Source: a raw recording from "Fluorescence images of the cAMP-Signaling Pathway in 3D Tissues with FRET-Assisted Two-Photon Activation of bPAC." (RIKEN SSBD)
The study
The authors fuse the light-activated adenylyl cyclase bPAC to mTFP1, a two-photon antenna meant to pass energy to bPAC by FRET (2pabPAC), so that cAMP production can be aimed at chosen cells in 3D tissue. PKA activity is read with the FRET sensor Booster-PKA in MDCK cysts and in the liver of sensor-transgenic mice.

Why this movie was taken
It is one of several mouse liver recordings with 2pabPAC; controls lack it or carry its Y72L mutant. Hepatocytes, in vivo imaging and channel identity are inferred. Left: sensor brightness (grey). Right: smoothed acceptor/donor ratio over the baseline median, shaded by brightness, from blue (0.85) through cyan, green and yellow to red (1.45 or more); higher means more PKA activity. Three runs of five frames, about 30 s apart: baseline, 0-121 s; after local two-photon stimulation, 206-326 s; after whole-field one-photon light (mercury lamp, inferred), 380-501 s. One black frame marks each pause, when light was presumably given; exact times, doses and targets are unknown. Imaging at 1040 nm, mean of five central planes 2 µm apart, background subtracted, enlarged to 0.530 µm/pixel. No motion or bleaching correction, so the ratio may drift slowly.

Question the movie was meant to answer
Does PKA activity differ between the three runs, and if so, where in the field?

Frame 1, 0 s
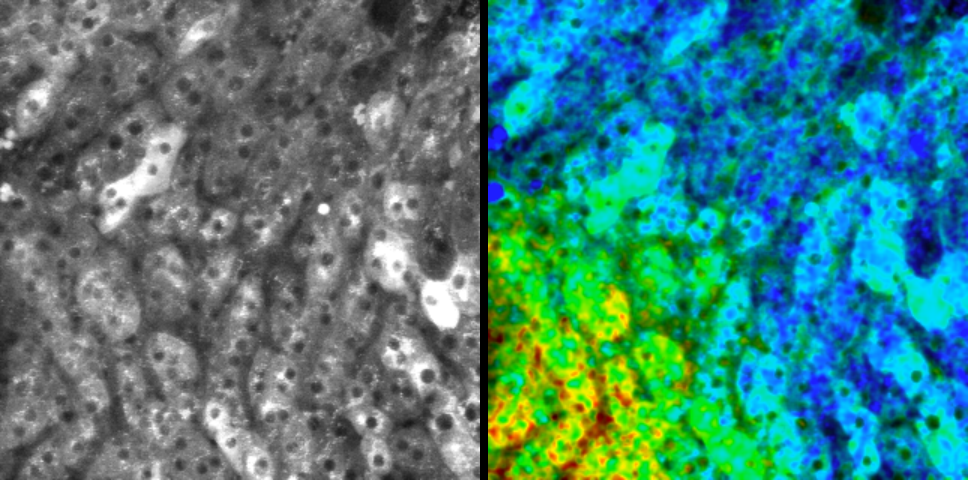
These are probably hepatocytes in a living mouse liver, arranged in plates separated by narrow, dim channels that are probably sinusoids. The cells carry Booster-PKA mainly in the cytoplasm, so their nuclei stand out as dark discs, and several cells appear binucleate, as is common in hepatocytes. A few are much brighter, probably because they hold more sensor; brightness does not identify which cells carry 2pabPAC.

In liver, glucagon normally acts through Gs to activate adenylyl cyclase. The resulting cAMP frees PKA's catalytic subunits, which promote glycogen breakdown and glucose production. 2pabPAC should bypass the receptor: two-photon light excites mTFP1, which passes energy to bPAC. The experiment asks whether local light raises PKA activity only in targeted cells, and how whole-field light compares.

No deliberate stimulus has yet been given, but the ratio is already uneven. It is low across most plates and high in one block of neighbouring plates at the field's edge. This could be a real difference in resting PKA activity, perhaps zonal. However, the elevation grades across cell borders and is often strongest in the sensor-poor gaps, so uneven background or optics is at least as likely. Later responses must therefore be judged against each cell's own baseline.

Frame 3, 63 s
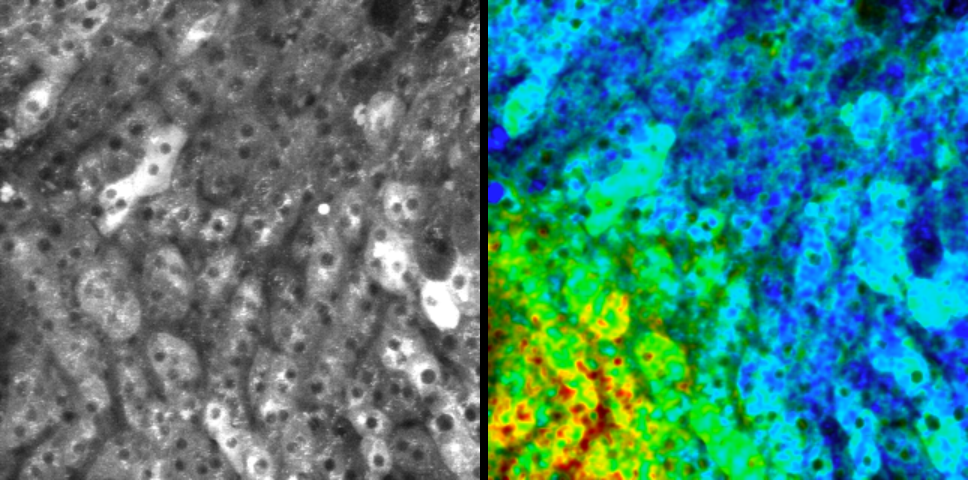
PKA activity shows no clear change over this first minute of baseline. The bright hepatocytes keep nearly the same ratios, and the elevated block at the field edge neither spreads nor fades; the small changes within cells come and go between frames. The tissue shifts briefly at about 31 s and largely returns, probably with breathing, so fine ratio changes at cell borders there should not be read as signaling.

This steadiness suggests that 1040 nm imaging is not progressively activating 2pabPAC. That is expected, because the blue-absorbing flavin of bPAC and its mTFP1 antenna should be excited only weakly at this wavelength, while Booster-PKA is a red-shifted sensor. A constant cAMP supply from bPAC's known dark activity, balanced by phosphodiesterases, could still be hidden in the baseline. The persistent high block fits either a stable resting difference or fixed background, so it does not separate the two.

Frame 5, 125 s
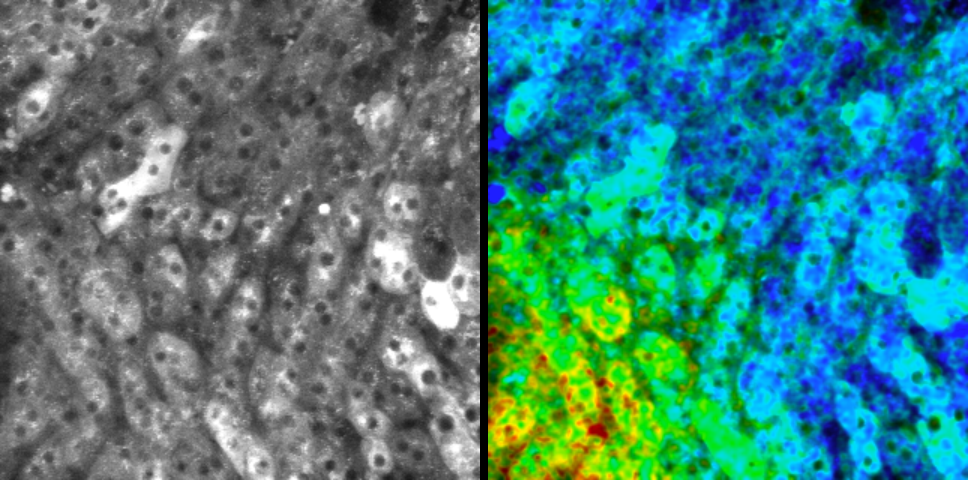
The hepatocytes reach the end of the baseline run with no clear change in PKA activity. The brightest cells keep their low ratios, and the two rounded cells bordering the high block still read above their neighbours on the low side. Neither the block nor its boundary advances. Its highest values still lie largely in a sensor-poor gap between plates and change shape from frame to frame, which favours noise or background there over kinase activity.

Booster-PKA reports the balance between phosphorylation by PKA and removal by phosphatases. A flat ratio over two minutes therefore suggests that both this balance and the cAMP supply behind it are near steady state, though slow or small changes could be missed. The tissue again moves slightly, and a few cells are cut at a somewhat different level, so a convincing response will need to fill a cell's cytoplasm and persist over several frames.

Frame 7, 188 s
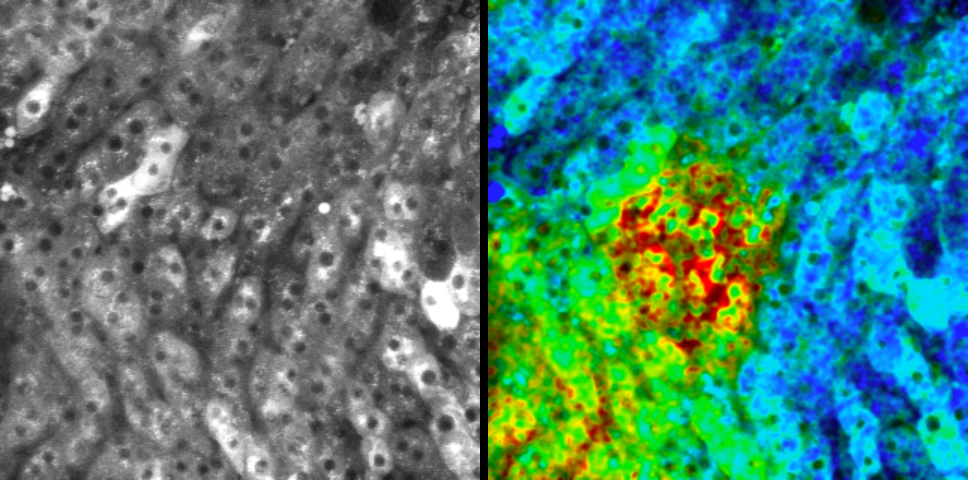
A compact group of hepatocytes now reports much higher PKA activity in the first image after local two-photon stimulation. Plates that averaged a ratio near 1.03 through the baseline now average about 1.27 across a patch roughly 90 by 110 µm, several cells wide, while distant cells change little and the older high block does not intensify. This localisation fits light-driven cAMP production by 2pabPAC, with PKA phosphorylating the sensor faster than phosphatases reverse it. The onset itself fell within the pause.

The large sensor-bright cell beside the patch rises only modestly, about twice as much on the side facing it as on the far side. It may have been partly illuminated, have little 2pabPAC, or receive cAMP through gap junctions, which connect hepatocytes in other work (PMC3887319).

Inside the patch the ratio is mottled, but the rise is the same in sensor-poor and sensor-rich parts, so a background change in dim gaps is an unlikely cause. A companion recording without 2pabPAC shows no rise after its own local light, and neither does one with the Y72L mutant, although that one was imaged later after its baseline. Both favour an antenna-dependent response over a light artefact, provided the doses were comparable.

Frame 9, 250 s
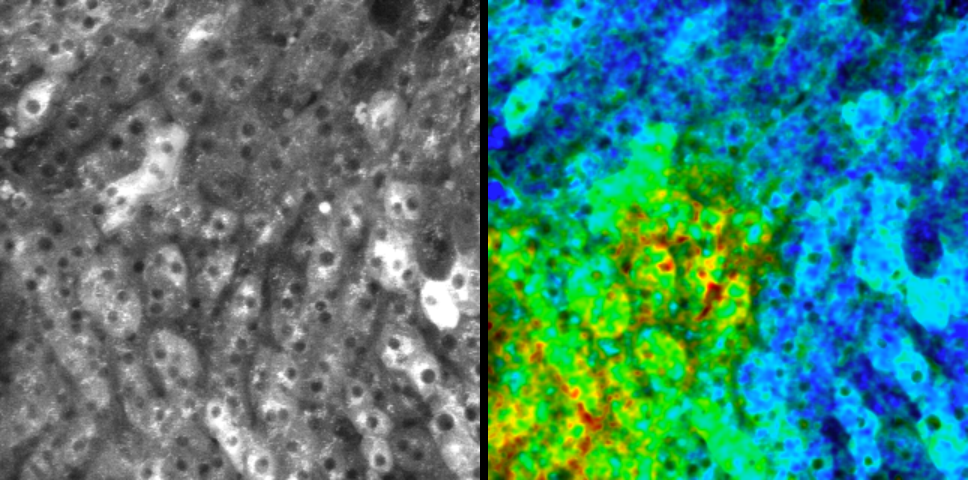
PKA activity in the stimulated hepatocytes is already falling. The patch read highest in the first image after the light and declines steadily over the next two, keeping a little under 60% of its rise after one minute. The margins fall further than the centre, with the side next to the older high block falling most, while a few dim spots inside stay high.

This fits a brief cAMP pulse. In other work bPAC activity decays in the dark with a time constant near 10 s, and after a short flash in neurons expressing a bPAC variant, cAMP falls within seconds while Booster-PKA takes about 10 minutes to reset (PMC8522238). The slower fall here therefore probably reflects PKA re-forming its inactive holoenzyme and phosphatases resetting the sensor more than bPAC itself.

The patch shrinks rather than widens, and neither the cells just outside it nor the sensor-bright neighbour show a delayed rise, so there is no visible sign of cAMP spreading through gap junctions. The reversal argues against permanent donor bleaching, and the lack of a rise in a companion recording without 2pabPAC weakens reversible photoswitching too. Distant cells and the older high block change little.

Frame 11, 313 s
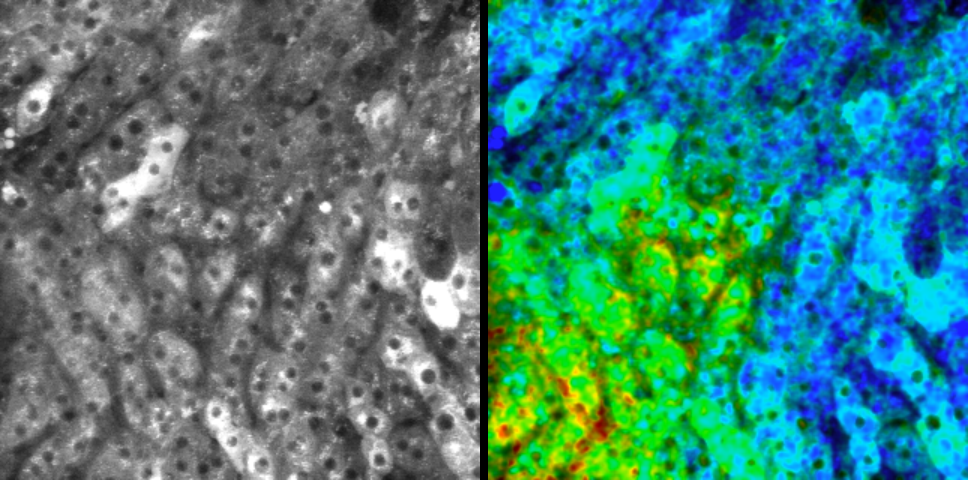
The stimulated hepatocytes keep losing PKA activity, by similar amounts in each half-minute. The patch ends this run at intermediate values, retaining about 40% of its first rise. The dim spots that had stayed high also fade, so they were late to fall rather than permanently altered. What remains includes the cytoplasm of a few moderately sensor-bright cells, which fits kinase activity better than peaks confined to dim gaps.

Across the run the decline is close to a single exponential with a time constant of about two minutes, with no clear break between a fast phase and a slow tail. One slow step, probably PKA shut-off or sensor dephosphorylation, could therefore set the pace; slow cAMP clearance would look the same because the ratio reports only their combined result. Five images are too few to exclude a second, slower component.

The elevation does not spread outward; the large sensor-bright neighbour drifts slightly down, giving no sign of delayed cAMP arrival. The older high block persists, though marginally lower than at baseline. The whole-field light will therefore act on cells that have not fully reset.

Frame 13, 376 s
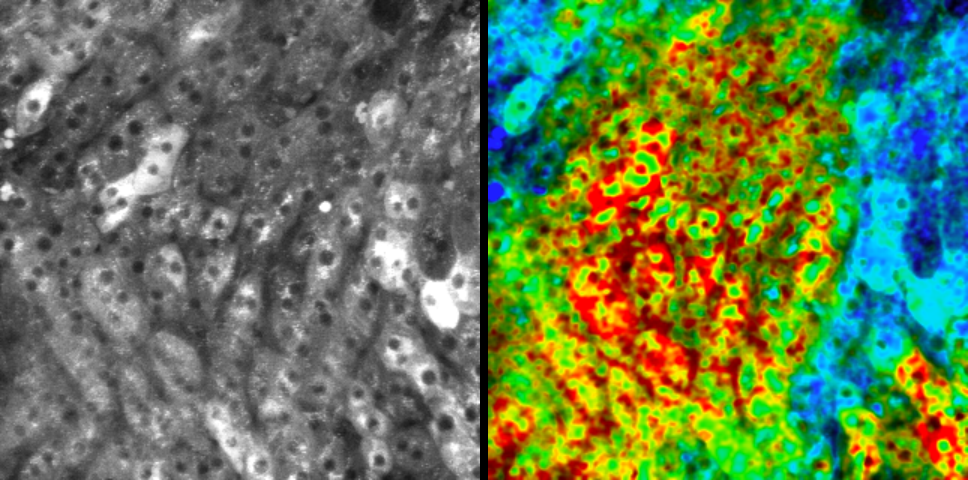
The whole-field light raises PKA activity across far more of the liver than the local stimulus did. In this first image after the pause over half of the field is raised: the earlier patch is high again, and plates beyond it, quiet through both earlier runs, go from a ratio near 0.96 to about 1.27. Blue-light excitation of bPAC itself probably made cAMP in these cells. This is supported by a companion Y72L recording, where whole-field light works although local light did not, while tissue without 2pabPAC shows only a slight change. The onset was not recorded.

The large sensor-bright hepatocyte now rises strongly, which argues against its having little 2pabPAC. Its weak first response more likely reflects partial illumination, though cAMP arriving from neighbours is possible.

The response is not universal. Several sensor-bright hepatocytes and their neighbours stay low behind a sharp border, while a separate group beyond them is high; cells in one far corner of the field are also low, including another sensor-bright one. Patchy 2pabPAC expression would explain this, although uneven lamp light could contribute. In the earlier patch the median ratio is about 1.35, slightly above the 1.29 first seen after local light, but it started from a raised 1.13 and the delays after each light are unknown.

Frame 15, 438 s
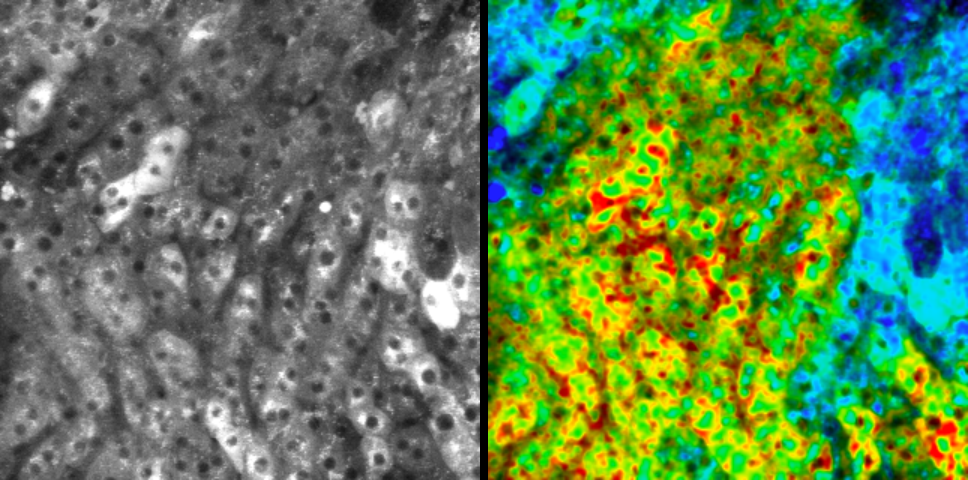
PKA activity first holds and even extends at its edges, then falls. In the first half-minute of this run the interior of the responding area is almost unchanged, but hepatocytes along its borders keep rising: a rim reaching about 15 µm, less than one cell width, into the low cells roughly doubles its small rise, the sensor-bright cell in the far corner begins to rise faintly, and plates toward the lower edge and between the main area and the separate group climb clearly. In the second half-minute nearly all of these fall, including the large sensor-bright cell and the oval cells below it, though the outermost cell of the separate group falls little.

The late rise at the edge could be cAMP passing from active cells through gap junctions; in other work hepatocytes are coupled by connexins 32 and 26 (PMC3887319), and connexin 26 lets cultured cells share cAMP (PMC3849486). Weakly lit or weakly expressing cells whose PKA responds more slowly would look similar. Blur from the interior would not, because the interior did not rise, and sideways tissue movement is too small.

The later fall again fits bPAC being off while phosphodiesterases and phosphatases catch up. Interior PKA may hold for half a minute because more cAMP was made than after local light. The sensor-bright cells more than about 25 µm behind the sharp border stay low.

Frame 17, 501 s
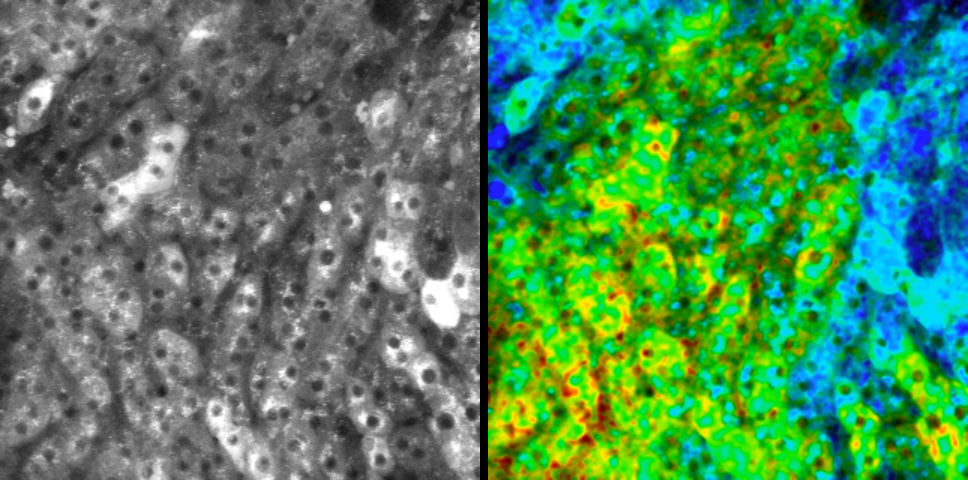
PKA activity keeps falling in the hepatocytes that responded to whole-field light. Each half-minute removes about a fifth of what remains, so the steps shrink as the signal does. The large sensor-bright cell and the oval cells below it lose most of their near-ceiling areas and end at intermediate values. The outermost cell of the separate group, which had stayed high, now falls too, so it was late rather than permanently altered, and the border cells that rose late also decline. The pace, a time constant of about two minutes, matches that after local light, as expected if the same slow PKA shut-off and dephosphorylation follow both cAMP pulses.

Recovery is incomplete when recording ends: many plates still read above their first-run level. Some of the highest remaining values lie in a sensor-poor gap between plates, where background makes the ratio unreliable.

The cells well behind the sharp border remain low throughout. The runs therefore differ clearly: quiet at baseline, a local transient, then a broader but patchy one. Separate recordings without 2pabPAC or with Y72L support 2pabPAC as the cause, but they come from other tissue, so the attribution in these particular cells remains an inference.

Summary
These are probably hepatocytes in a living mouse liver, reporting PKA activity with Booster-PKA. 2pabPAC is meant to turn light into cAMP, which frees PKA's catalytic subunits; phosphodiesterases and phosphatases should then reverse the signal.

Through baseline (0-121 s), ratios stayed steady, including a persistently high block at the field edge. In the first image after local two-photon light (about 206 s), PKA activity was high in a group of cells roughly 90 by 110 µm, the ratio rising from about 1.03 to 1.27. It fell steadily, with a time constant of about two minutes, and kept about 40% of the rise at 326 s, without visible spread.

After whole-field light (about 380 s), activity was high across more than half of the field, including the sensor-bright cell that had responded only modestly before. Other sensor-bright cells behind a sharp border stayed low. For about half a minute the interior held while border cells kept rising; activity then declined at a similar pace, still incompletely recovered at 501 s. Transient cAMP production explains this sequence, but cAMP itself was not measured and both onsets fell within pauses.

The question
Yes, the PKA readout differs between runs, and the movie shows where clearly. Baseline is stable to about 0.01 in ratio. After local light, the rise is confined to one patch near the middle of the field, beside the large sensor-bright cell; it is strongest in the run's first image and still visible at the end of that run. After whole-field light, it covers that patch and most surrounding plates, plus a separate group beyond the low cells; it is weaker by 501 s.

The cause is supported by companion recordings. Local light produced no rise without 2pabPAC or with Y72L, while two other 2pabPAC livers responded locally; whole-field light worked with Y72L but changed the ratio only slightly without 2pabPAC. This fits antenna-dependent two-photon activation and direct one-photon activation of bPAC. Limits remain: doses, targets and delays are unknown, the Y72L images followed a longer pause, and residual activity preceded the second stimulus, so peak sizes cannot be compared fairly.

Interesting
1. Sensor-bright hepatocytes beside a dark, probably vascular space stay low after whole-field light, while cells beyond them respond. They may lack 2pabPAC, be shaded by overlying blood, or clear cAMP faster. The non-response is clear; its cause is not. Image mTFP1, then give forskolin or glucagon.

2. After whole-field light, cells at the border of the active area rise late, reaching about 15 µm into the low cells, while the interior no longer rises. No such spread followed local light, and it was much smaller in the companion recordings. cAMP may cross gap junctions, or weakly stimulated edge cells may simply respond slowly. The late rise is clear; confidence in spread is low. Stimulate one cell while imaging a cAMP sensor faster, with and without phosphodiesterase or gap-junction inhibitors.

3. Decline starts later after whole-field light than after local light, then runs at the same pace of about two minutes. In other work bPAC activity decays with a time constant near 10 s and cAMP falls within seconds after a flash, but Booster-PKA takes about 10 minutes to reset (PMC8522238), so PKA shut-off or dephosphorylation probably sets this pace. More cAMP, saturated PKA or a different delay between light and imaging could explain the later start. Confidence is moderate for the pace and low for the delay. Vary the dose in rested tissue, record the onset, and inhibit phosphatases or phosphodiesterases in turn.

